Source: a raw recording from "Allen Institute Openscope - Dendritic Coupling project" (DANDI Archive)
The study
The authors image layer 2/3 or layer 5 pyramidal neurons in visual cortex of awake head-fixed mice, to test whether coupling between apical dendrites and cell bodies depends on how well visual input matches predictions. Mice were habituated to Gabor-patch sequences and natural movies, whose patterns were violated in later sessions.

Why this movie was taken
It is an excerpt of one of many recordings, not chosen for its content. Female mouse 655580 (Rbp4-Cre;Camk2a-tTA;Ai93, 114 days old), lateromedial visual area; GCaMP6f in layer 5 pyramidal neurons (brighter when calcium rises with activity). Two-photon planes recorded simultaneously at 9.5 Hz: left, nominal depth 24 µm, aimed at apical dendrites; right, 349 µm, aimed at cell bodies. A bright cell can ghost at the same spot in the other panel. Gabor sequences run throughout (four 0.3 s images, 0.3 s blank, every 1.5 s); pattern-violating sequences 7.8 to 12.0 s and 33.3 to 37.5 s. Recorded running speed is 0 throughout. Clip 0 to 50.12 s, 160 frames, each averaging 3 raw frames (about 0.3 s), so faster changes are blurred. Motion-corrected and denoised by the authors; contrast fixed separately per panel over a narrow range, gamma 0.7; panels shrunk. Scale not recorded; view may be rotated or mirrored.

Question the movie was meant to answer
Does calcium activity in either plane change during regular or pattern-violating sequences, and are changes in the two planes related?

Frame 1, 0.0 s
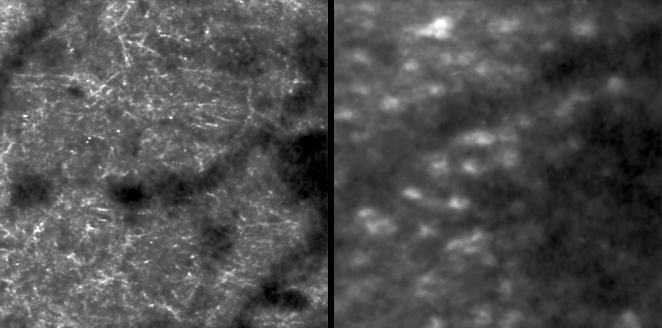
Layer 5 pyramidal neurons span the cortical depth, and this recording samples both ends: the apical tufts in layer 1, just under the pia, and a deeper plane where their cell bodies are expected. In general, tufts collect long-range feedback and modulatory input, while basal and perisomatic dendrites receive more local and feedforward drive. Back-propagating spikes and dendritic calcium spikes can link the two compartments. The experiment asks whether that link shifts when a Gabor sequence breaks the learned pattern. GCaMP6f reports calcium entering with spikes or dendritic events, filtered by its slow decay.

At the start, with regular sequences running and the mouse stationary, the tuft plane is a dense mesh of thin, beaded processes with a few longer branches, so many neurons' dendrites intermingle here and cannot be traced to particular somata. Unlabelled blood vessels run through it as dark bands. In the deep plane, rounded, blurred profiles, probably somata, stand out at differing brightness, one group strongest. Few are visible in the close-up's dim side, probably because overlying vessels absorb and scatter light, so dimness there need not mean silence. Since resting brightness also depends on GCaMP expression, this single frame sets a baseline and cannot show who is active.

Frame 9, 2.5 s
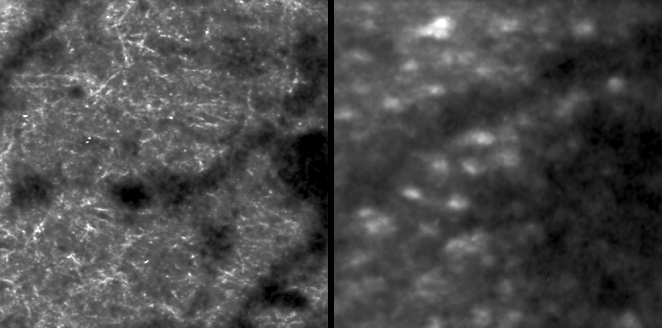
One bright group of deep-plane profiles, away from the central cluster, probably contains neurons that fire weakly as the regular sequences continue. Two touching members brighten by about a quarter at 1.9 to 2.2 s and are almost back to their earlier level by 2.5 s. A rise and fall this quick, with other somata nearly unchanged, fits a few spikes better than drift, though their high resting signal makes the change easy to overlook and a brief depth shift is not excluded.

The beaded tuft mesh keeps its pattern, with no branch flashing and decaying at that time, so this weak event has no identifiable dendritic partner.

The dim side of the deep plane darkens slightly, but diffusely and without outlining any cell, so this is more likely a change in background signal than neurons falling silent.

More than one sequence cycle has passed without a visible population-wide response. In general, visual responses in cortex are sparse. In GCaMP6 mice imaged under typical population conditions, fewer than about a tenth of isolated single spikes are detected [PMC8060029], so this is a quiet baseline, not proof of inactivity.

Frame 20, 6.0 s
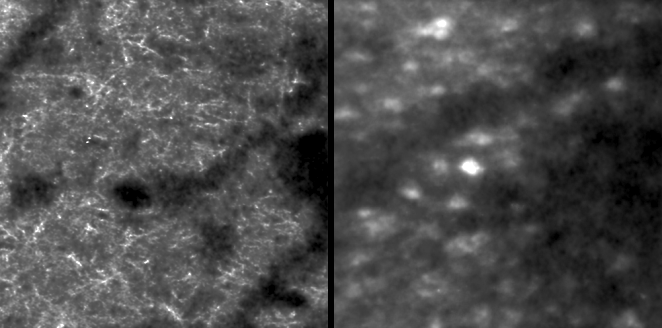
One layer 5 neuron has probably just fired a burst of action potentials. Its soma-like profile, in the central cluster of the deep plane, is close to resting brightness through 5.7 s and is the brightest object there by 6.0 s. Such a jump within one 0.3 s frame, confined to one cell, fits calcium entering through voltage-gated channels during spiking. A focal shift should have changed its neighbours too, and they hold steady. In general, GCaMP6f responds more strongly to several closely spaced spikes than to one.

The regular sequences are still running, so this event precedes the first pattern violation. It could be a response to a particular Gabor image or spontaneous firing; one event cannot separate these.

No tuft branch flashes comparably, but three separate short branches are each already about a fifth brighter in this same frame, and a faint deep-plane cell on the dim side also begins to rise. Dendritic and somatic calcium may therefore be starting to climb within the same 0.3 s. Shared timing alone cannot say whether any of these branches belongs to the bursting neuron.

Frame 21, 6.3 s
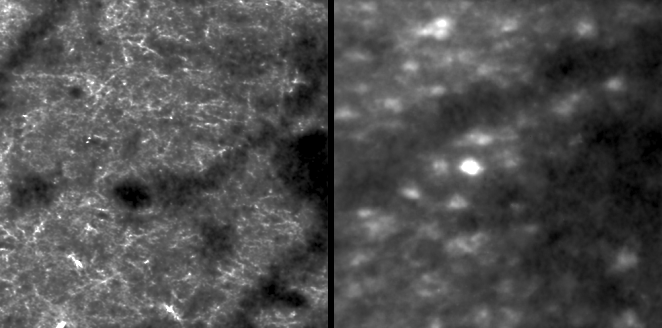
Calcium has now risen strongly in the apical tufts as well as in the deep plane. Three short, separate tuft branches brighten together to their peak while the texture of the surrounding mesh keeps its pattern, which argues against a depth shift. They could belong to one neuron whose tuft had a dendritic calcium spike or received back-propagating spikes, or to several neurons active together. The deep plane shows no matching flash at the same spots, so these are unlikely to be ghosts.

A second deep-plane cell, on the dim side, brightens in the same frame, supporting the earlier caution that dimness there is not silence. The first neuron stays bright, as expected from sustained firing or slow GCaMP6f decay.

The branches and the dim-side cell both reach only a small part of their gain at 6.0 s and most of it now, whereas the first soma had gained most of its visible signal by 6.0 s. Onsets therefore overlap within a frame and only the main rise is later. Back-propagation takes milliseconds, so this does not by itself suggest conduction from the first cell. The second cell's time course fits the tufts better, but coincidence cannot establish shared identity. Regular sequences are still running, so pattern violation cannot explain this.

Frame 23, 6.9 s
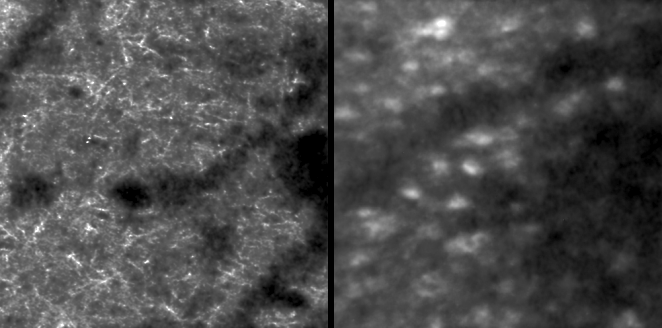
Both compartments are now clearing calcium, so the firing was brief. The central soma has lost well over half of its visible gain by 6.6 s and most of it by 6.9 s, when a modest excess remains. The three tuft branches and the dim-side cell still glow at 6.6 s and have largely faded by 6.9 s. Underneath, membrane pumps, exchangers and uptake into the endoplasmic reticulum are probably removing calcium while GCaMP6f releases it. In general, this indicator decays over a few hundred milliseconds after short bursts, so sustained firing of the first neuron, left open earlier, now looks unlikely.

The dim-side cell and the tuft branches have shared both rise and fall, whereas the first soma was ahead in both. That strengthens the timing match for the second cell, but with 0.3 s averaging and a single event it still cannot show that they are one neuron.

A faint diffuse glow rises and falls in both planes at the same time, including over vessels, where no labelled dendrites are expected. Out-of-focus or shared detection background probably explains much of it, so it is not evidence of coupling. The event ended before the first violation.

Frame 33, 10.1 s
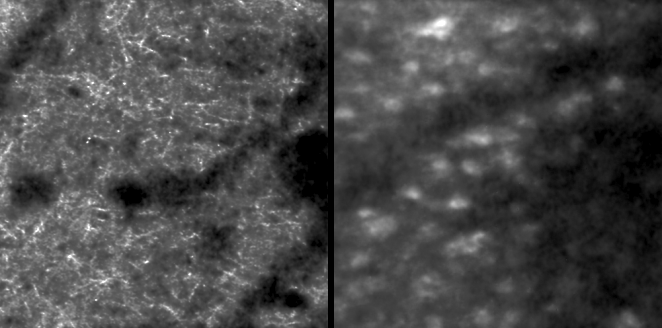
An apical tuft branch takes up calcium during the first pattern-violating block, which began at 7.8 s. A short branch near the edge of the tuft view brightens slightly by 8.2 s, flashes at 8.5 s and is mostly back to baseline by 8.8 s, while neighbouring processes hold steady. A local dendritic spike, strong synaptic input or back-propagating spikes could cause this. No soma in the deep plane brightens with it.

Timing argues against reading it as a response to the violation itself. In published work with this task, the unexpected image replaces the fourth of the sequence [PMC10860604]. If the block edge marks a sequence onset, that image would first appear at about 8.7 s, after the branch had begun to rise. One branch active at 6.3 s also brightens slightly near 9.1 s, but too weakly to interpret.

The earlier burst meanwhile finishes clearing. The central soma drops to about its neighbours' level by 7.6 to 7.9 s and stays there; a fast fall with a weaker tail fits calcium clearance plus GCaMP6f unbinding.

One small dendritic event in one or two sequences is too little to judge a violation effect, and without a somatic partner it leaves coupling untested.

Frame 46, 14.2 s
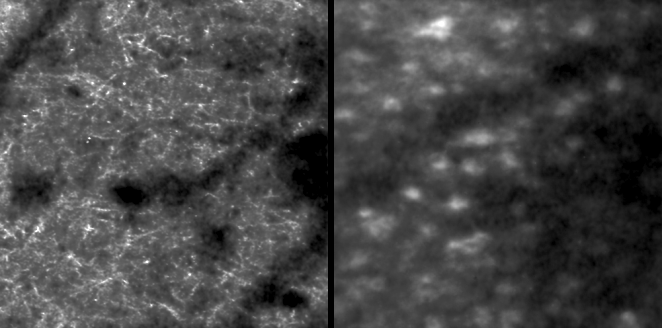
Neither compartment produces a strong calcium event through the rest of the violation block or the first two seconds after regular sequences return. The bursting neuron of the central cluster stays at its neighbours' level, and no set of tuft branches flashes together. One profile at the top of the central cluster is modestly brighter at 10.7 to 11.0 s and back by 11.3 s. That could be a few spikes, but the change is about a fifth of its resting signal and is not matched in the tufts.

By 14.2 s the tuft mesh differs subtly: some fine branches become clearer while others fade. Several deep-plane profiles also soften or sharpen slightly. Mixed small changes in both planes fit a slight brain movement in depth better than coordinated firing, and a stationary wheel does not rule out small postural or breathing movements.

The first violation block has therefore held only sparse activity: one brief tuft event near its start and this weak deep-plane change. Neither separates violation from chance. Error-related input could still be subthreshold, confined to few cells, or averaged away, and without a paired event coupling cannot be judged here.

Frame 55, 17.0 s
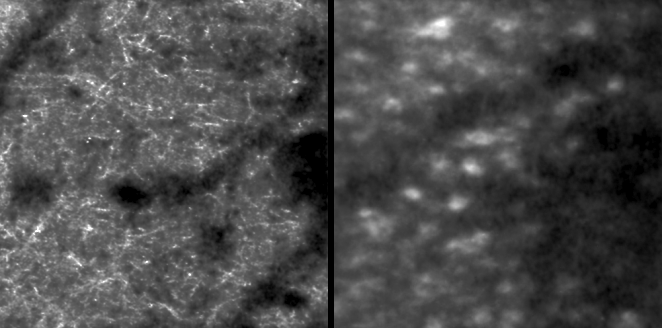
The central layer 5 neuron that fired at 6.0 s has probably just begun another burst. The rise occupies the same profile, at the same place and with the same outline. It is at resting brightness through 16.4 s and stands out clearly by 17.0 s, while its immediate neighbours barely change. A rise this abrupt and confined to one cell fits spike-driven calcium entry better than a depth shift.

Regular sequences resumed about five seconds earlier, so this is not a direct response to violation. If the start of the violation block marks a sequence onset, a regular sequence begins near 16.8 s, so this rise falls during its first images. The first burst rose around the blank before an onset. That gives no support for locking to one image, although two events are too few to decide.

In the tufts, a small group of processes beside the large vessel brightens at 15.1 s and is gone by 15.8 s, well before the soma. It rises and falls within about two frames while nearby processes hold steady, so it is probably a local calcium event. One short branch looks clearer at 17.0 s, but nearby branches also shift subtly, so coupling remains unproven.

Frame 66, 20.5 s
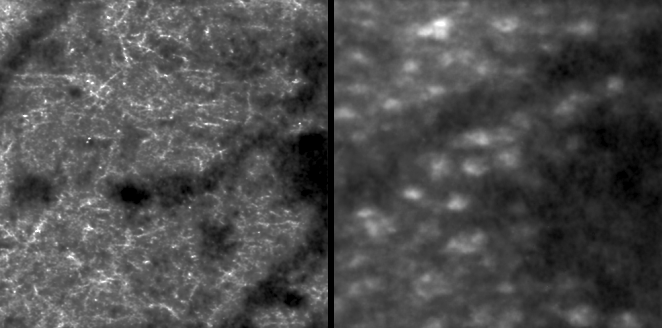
The central layer 5 neuron keeps taking in calcium after 17.0 s, and its soma-like profile is brightest at 17.3 s, probably because further spikes added calcium faster than it was cleared. By 17.7 s it is already falling, by 18.3 s it has lost most of that gain, and from about 19.2 s it holds near its neighbours' level. This rapid fall with a short tail resembles the recovery after the 6.0 s event and suggests that firing stopped soon after the peak. At least one further regular sequence passes without another such burst, so this neuron did not respond reliably to every repeat; spontaneous firing remains possible.

A second deep-plane profile, at the lower margin of the dim side, behaves differently. It brightens slowly from about 18 s and roughly doubles by 20.5 s. A ramp over two seconds could reflect a run of spaced spikes rather than one burst; drift may contribute, although profiles elsewhere do not change alike.

The tuft mesh shows no coordinated flash at the somatic peak or during the decay. In mouse V1, about 40% of layer 5 somatic calcium events weaken before the tuft [PMC6974354]. This cell's own tuft has not been identified, so coupling remains untested.

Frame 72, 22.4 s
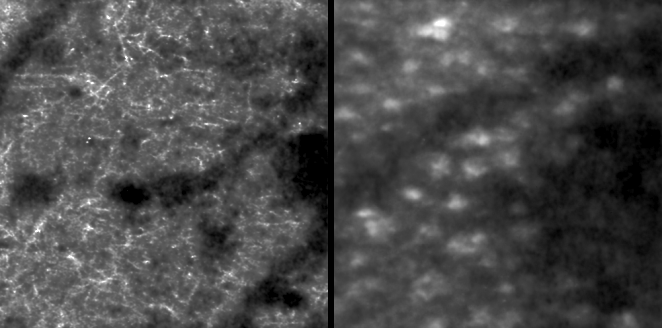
A cluster of apical tuft processes beside the large vessel, the same group that flashed at 15.1 s, takes up calcium abruptly at 21.1 s, probably through a local dendritic spike, strong synaptic input or back-propagating spikes. It is still bright at 21.4 s, fades by 21.8 s and is near baseline by 22.1 s. A few other tuft sites elsewhere brighten briefly at 21.4 to 21.8 s, so this is a more active moment than one local event.

In the deep plane, a soma-like profile apart from the central cluster begins to brighten at 21.1 s, peaks at 21.4 s and largely recovers by 22.1 s, while the larger profile touching it changes little. A short burst in one cell explains this better than a depth shift. The two signals occupy different lateral positions, so neither ghosts the other. The profile at the lower margin of the dim side meanwhile fades slowly from its maximum at 20.5 s.

The tuft peaks one frame before the soma, the reverse of 6.0 s, but their onsets overlap. That could fit dendrite-driven firing, yet the separation is lateral, identity is unknown and one pairing could be chance. Regular sequences are running, with the tuft rise around the blank or next onset, so violation is not the trigger.

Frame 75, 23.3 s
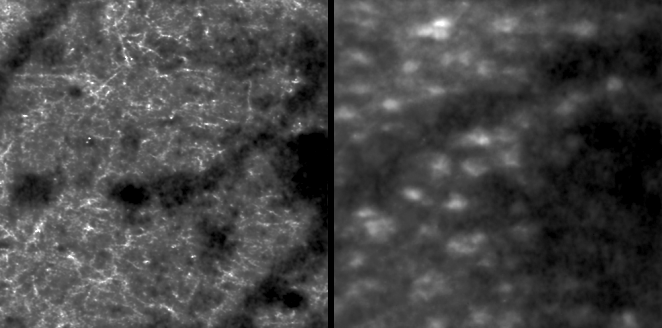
Most of the layer 5 population has returned to quiet, and recovery is the main process in the deep plane. In the pair of touching deep-plane profiles apart from the central cluster, the smaller one is still slightly brighter at 22.4 s and fades further by 23.3 s, while its larger partner holds steady. Slow removal of residual calcium explains this tail better than renewed firing.

In the tufts, one small branch segment away from the large vessel brightens abruptly at 23.3 s. Nearby processes stay steady, so local calcium entry is likelier than a depth shift, although a single frame cannot show its decay. No soma rises with it.

The dim side of the deep plane darkens slightly and diffusely, without outlining any cell, so lower background signal or a small depth shift is likelier than particular neurons falling silent.

No new paired event follows, so the tuft-then-soma sequence remains a single, possibly coincidental, example during regular sequences.

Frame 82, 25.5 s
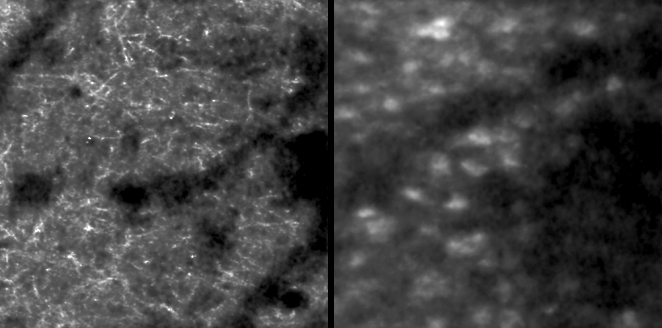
The layer 5 neurons stay quiet in both compartments as more than one further regular-sequence cycle passes. The central somata hold nearly steady brightness, including the cell that peaked at 17.7 s, and the touching pair apart from them shows no renewed rise. No group of tuft branches flashes and decays as the cluster beside the large vessel did at 21.1 s.

The remaining changes are slow and mixed. Some central somata become slightly crisper in outline from about 24.6 s without a jump in brightness, while some tuft branches grow clearer and others fade. A small depth drift of the brain probably explains both better than calcium entry. The deep plane's dim side darkens a little further, again without outlining cells.

The earlier bursts are therefore not repeated on every sequence, which favours occasional or spontaneous firing over a reliable stimulus-locked response, though subthreshold or single-spike responses could be missed. Without an event in either plane, this stretch says nothing about coupling.

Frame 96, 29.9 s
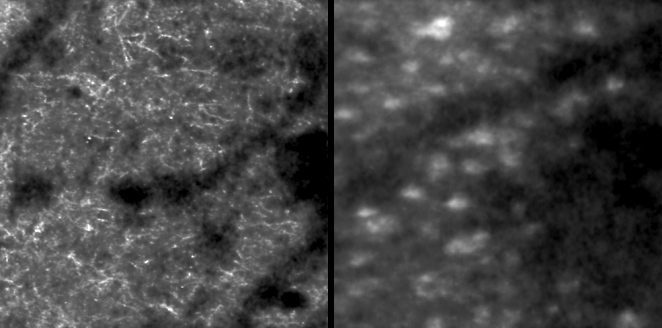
One layer 5 neuron probably fires a strong burst from about 27.4 s: the smaller of the two touching deep-plane profiles, which also brightened at 21.4 s. It is at rest at 27.1 s, has gained most of its visible signal by 27.4 s and is the brightest object in its plane at 27.7 s, saturating the display, so the true peak is hidden. Its larger partner hardly changes, which argues against a depth shift. Most of the signal is gone by 28.4 s, and a small excess still lingers at 29.9 s, consistent with brief spiking followed by calcium clearance. A soma at the top of the central cluster brightens by about half over the same frames and fades by 29.3 s, probably from fewer spikes.

No tuft cluster flashes at 27.4 to 27.7 s, unlike at 21.1 s; only small isolated spots brighten weakly. That weakens the earlier tuft–soma pairing, though a very brief tuft event could have been missed. If block edges mark onsets, this cell's rises at about 21.4 and 27.4 s both fall in the first half of a regular sequence. Possible image preference remains speculative, because cycles between them passed without a comparable burst.

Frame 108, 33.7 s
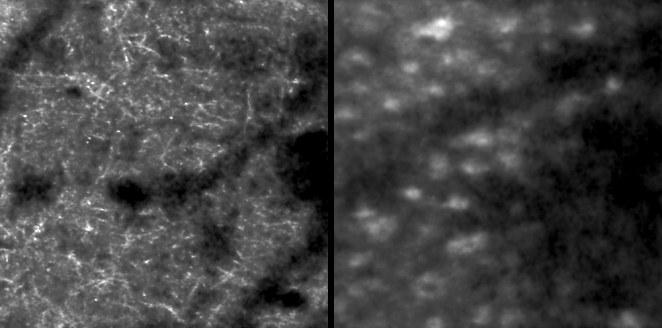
Both compartments show a modest calcium event in the last regular sequences before the second violation block. Two tuft segments brighten at 30.6 s, one clearly and the other weakly, and fade over the next two frames. A deep-plane profile below the central cluster starts to rise in the same frame, peaks at 30.9 s and is near its earlier level by about 32 s. Neighbours in both planes change little, so calcium entry is likelier than drift. The sites lie apart laterally, so neither ghosts the other. A shared parent neuron is possible, but one loose coincidence cannot show it.

The smaller of the two touching deep-plane profiles meanwhile finishes clearing calcium, reaching rest by about 31 s.

Farther from the central cluster, one profile resolves into a ring by 31.8 to 32.5 s. GCaMP6f is normally kept out of the nucleus, so a dark centre supports reading this profile as a soma; a slight depth shift could have exposed it.

By 33.7 s the second violation block is only 0.4 s old. In published versions of this task the unexpected image comes fourth [PMC10860604], so it may not have appeared yet, and the quiet since then says nothing about violation.

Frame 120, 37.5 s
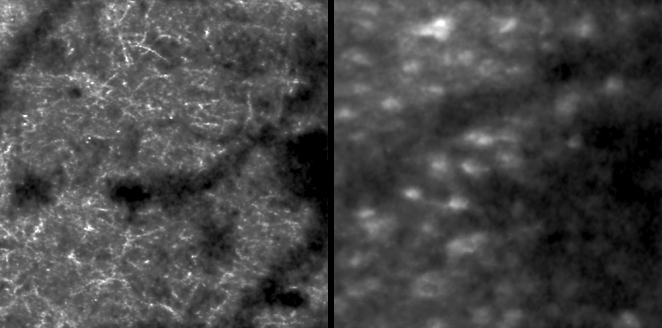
The layer 5 neurons pass through nearly all of the second violation block without a clear burst in either compartment. The central somata hold nearly steady brightness, and no group of tuft branches flashes and decays.

What changes is slow and probably mechanical: the brain seems to drift slightly in depth. Over several seconds, the brightest central profile sharpens into two lobes, perhaps two touching somata. In the tufts, some longer branches become clearer while a beaded patch nearby fades. Calcium entry should instead brighten a cell abruptly without resolving new structure.

Two deep-plane profiles are possible exceptions. A small one on the dim side emerges faintly from about 34.4 s, then brightens more distinctly between 36.9 and 37.5 s, as the block ends. An elongated one far from the central cluster brightens by roughly a third between about 35.9 and 37.5 s. Drift probably explains the gradual parts; the last step of the small profile could be weak firing. No tuft branch brightens clearly with either, so this block still gives no convincing violation response or test of coupling.

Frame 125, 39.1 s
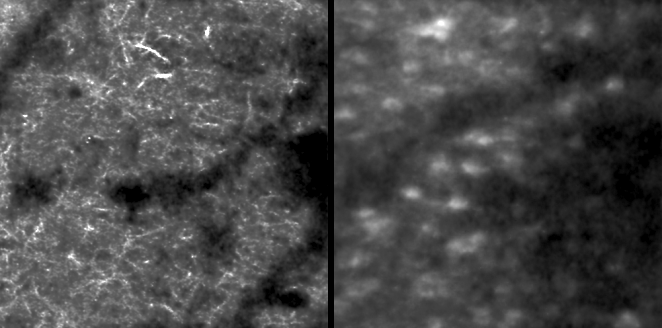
A set of apical tuft branches takes up calcium abruptly at 39.1 s, probably through a dendritic spike or back-propagating spikes. One long branch, a shorter one below it and a separate stub all saturate the display within one frame, while neighbouring branches stay steady. Shared timing suggests one neuron's tuft crossing the imaging plane in pieces, though several neurons could be co-active.

In the deep plane only a very faint profile at the margin of the dim side begins to brighten by 39.1 s, and too slightly to call a somatic event yet. The parent cell may lie outside the view, the calcium event may be confined to the dendrites, or a somatic rise may still be building. The small dim-side profile that brightened at 37.5 s instead falls back to its earlier faint level by about 38.1 s. That supports weak firing, although drift remains possible.

Regular sequences have been running again for more than a second, so violation did not coincide with this event. If block edges mark onsets, the tuft rises near 6.3, 15.1, 21.1 and 39.1 s all fall around a sequence onset. The events at 8.5 and 30.6 s do not, and most onsets evoke nothing visible, so locking is doubtful.

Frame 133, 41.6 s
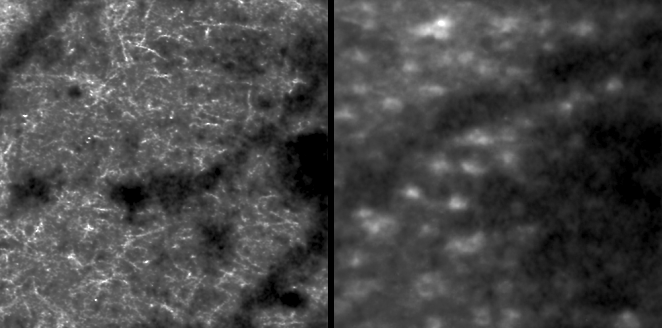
The tuft branches and a deep-plane cell take in and clear calcium together. By 39.4 s the long branch, the shorter one below it and the stub are all brighter, with more of their lengths lit, and a fourth segment farther off joins them. In the same frame a soma-like profile at the margin of the deep plane's dim side, barely visible before, brightens about fourfold. Branches and profile are already weaker at 39.7 s, have lost most of their gain by 40.0 s and leave only a faint tail by 40.7 s. The sites differ laterally and none has a ghost in the other plane.

This matching rise, peak and fall is the closest tuft–soma agreement so far. It fits one neuron's tuft and soma joined by a back-propagating burst or dendritic spike, as expected from mouse V1, where almost all layer 5 tuft events are also seen at the soma [PMC6974354]. Co-active neurons remain possible, because the dendrites are not traced and the event is single.

If block edges mark onsets, the onset near 40.8 s evokes no repeat in these branches. A different small branch segment brightens at 41.0 to 41.3 s and is gone by 41.6 s, without a visible somatic partner.

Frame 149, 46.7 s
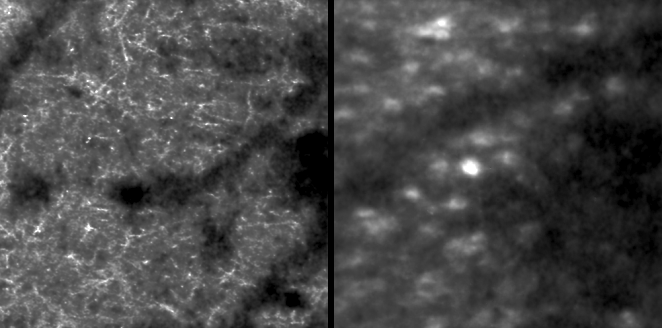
The central layer 5 neuron that fired at 6.0 and 17.0 s has probably just begun a third, strong burst. Its soma-like profile is near resting brightness through 46.3 s and saturates the display by 46.7 s, hiding the true height, while its neighbours barely change. Spike-driven calcium entry explains this better than a depth shift. The tuft mesh shows no matching flash, but the cell's own tuft is unidentified.

Earlier, another set of tuft branches was active, distinct from the branches that lit up at 39.4 s. A long branch beside the former stub and a small segment farther along brighten together at 42.6 s, dip, brighten again at 44.1 s and fade by about 45 s. The same two places brightened at 30.6 s, so they may belong to one neuron that is engaged repeatedly. A single bright point in another part of the mesh, perhaps a dendrite crossing the plane end-on, rises at 44.8 s, peaks at 45.1 s and decays by about 46 s. No soma brightens clearly with either.

Each compartment has thus been active without visible partner activity, which could mean weak coupling or simply different neurons. Regular sequences run throughout, so violation did not coincide with these events. If block edges mark onsets, the somatic rise falls around an onset near 46.8 s.

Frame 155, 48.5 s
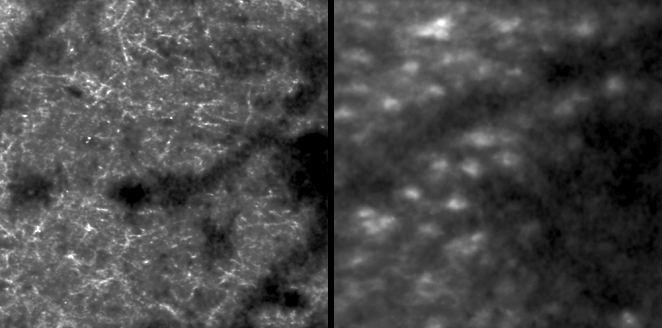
The central layer 5 neuron stops its burst and clears the calcium it took in. Its soma stays saturated through 47.0 s, so further spikes could still have been adding calcium then. It loses most of the visible gain by 47.3 s, and by about 47.9 s it sits near its neighbours' brightness, where it remains. This steep fall with a short tail repeats the pattern after its two earlier bursts. It fits firing that ended around 47.0 s, followed by calcium extrusion and unbinding from GCaMP6f.

The dim-side cell that fired at 6.3 s brightens weakly for one frame at 47.3 s, just after the central soma's peak. The two cells may share some input, but the 17.3 s burst had no such companion. A neighbouring soma in the central cluster is also slightly brighter around 47.6 s, and part of the larger profile in the touching pair brightens at 48.5 s; weak firing could explain both.

No group of tuft branches rises or decays with the central soma, so even a strong burst has no identifiable tuft partner in view. If block edges mark onsets, a regular sequence has only just started near 48.3 s, too recently to test for a repeat.

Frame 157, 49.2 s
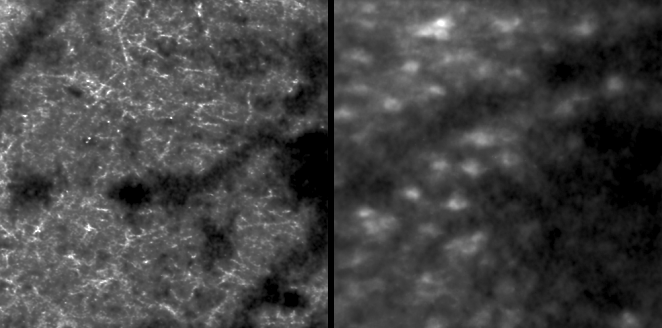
A short apical tuft branch takes up calcium during the regular sequence that began near 48.3 s, if block edges mark onsets. It starts to brighten by 48.9 s and is bright at 49.2 s while neighbouring processes hold steady, which fits a local dendritic event or back-propagating spikes better than a depth shift. It lies along, or very near, the segment that flickered at 23.3 and 41.3 s, so the same dendrite may have been engaged more than once.

No soma in the deep plane rises with it. The central somata hold nearly steady, including the cell that burst around 46.7 s, so its firing has not resumed. In the touching pair apart from the central cluster, the larger member dims from 48.5 to 49.2 s after brightening briefly at 48.5 s, while the small profile against it changes less. A single-frame rise and fall fits calcium clearing after weak firing, though a small depth shift remains plausible.

The tuft event therefore has no identifiable partner. In mouse V1 almost all layer 5 tuft events are also seen at the soma [PMC6974354], so its parent cell probably lies outside the view or depth imaged here. The interval adds no test of coupling.

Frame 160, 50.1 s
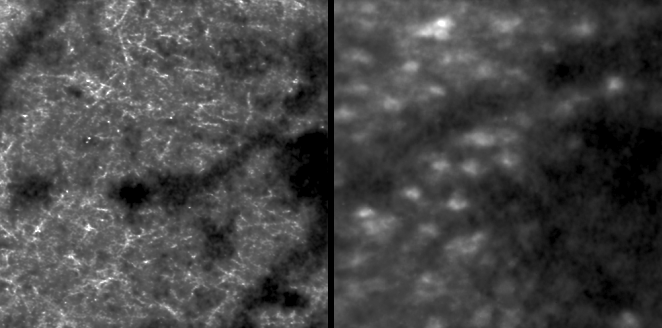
The layer 5 neurons end the recording mostly quiet, with possible weak calcium rises in the deep plane. A rounded, soma-like profile on the dim side brightens slightly at 49.8 s, then becomes clearly brighter and more compact at 50.1 s. The smaller of the two touching profiles also rises a little. A few spikes could do this, but a profile at the edge of the central cluster sharpens slightly too, so a small depth shift remains plausible. The recording stops before any decay could decide. The tuft branch that flashed at 49.2 s has faded and no other flashes.

Across the clip, calcium rises were sparse in both planes. All but one of the clear ones fell during regular sequences; the exception, a tuft branch at 8.5 s, began before the unexpected image was due. The violation blocks total only about 8 s, so this scarcity could be chance. The closest agreement between planes came at 39.4 s, when several tuft branches and one deep profile rose and fell together; looser pairings came near 6.3, 21.1 and 30.6 s. The central neuron's bursts at 17.3 and 47.0 s had no visible tuft partner. With dendrites not traced to somata, this excerpt suggests but does not demonstrate coupling.

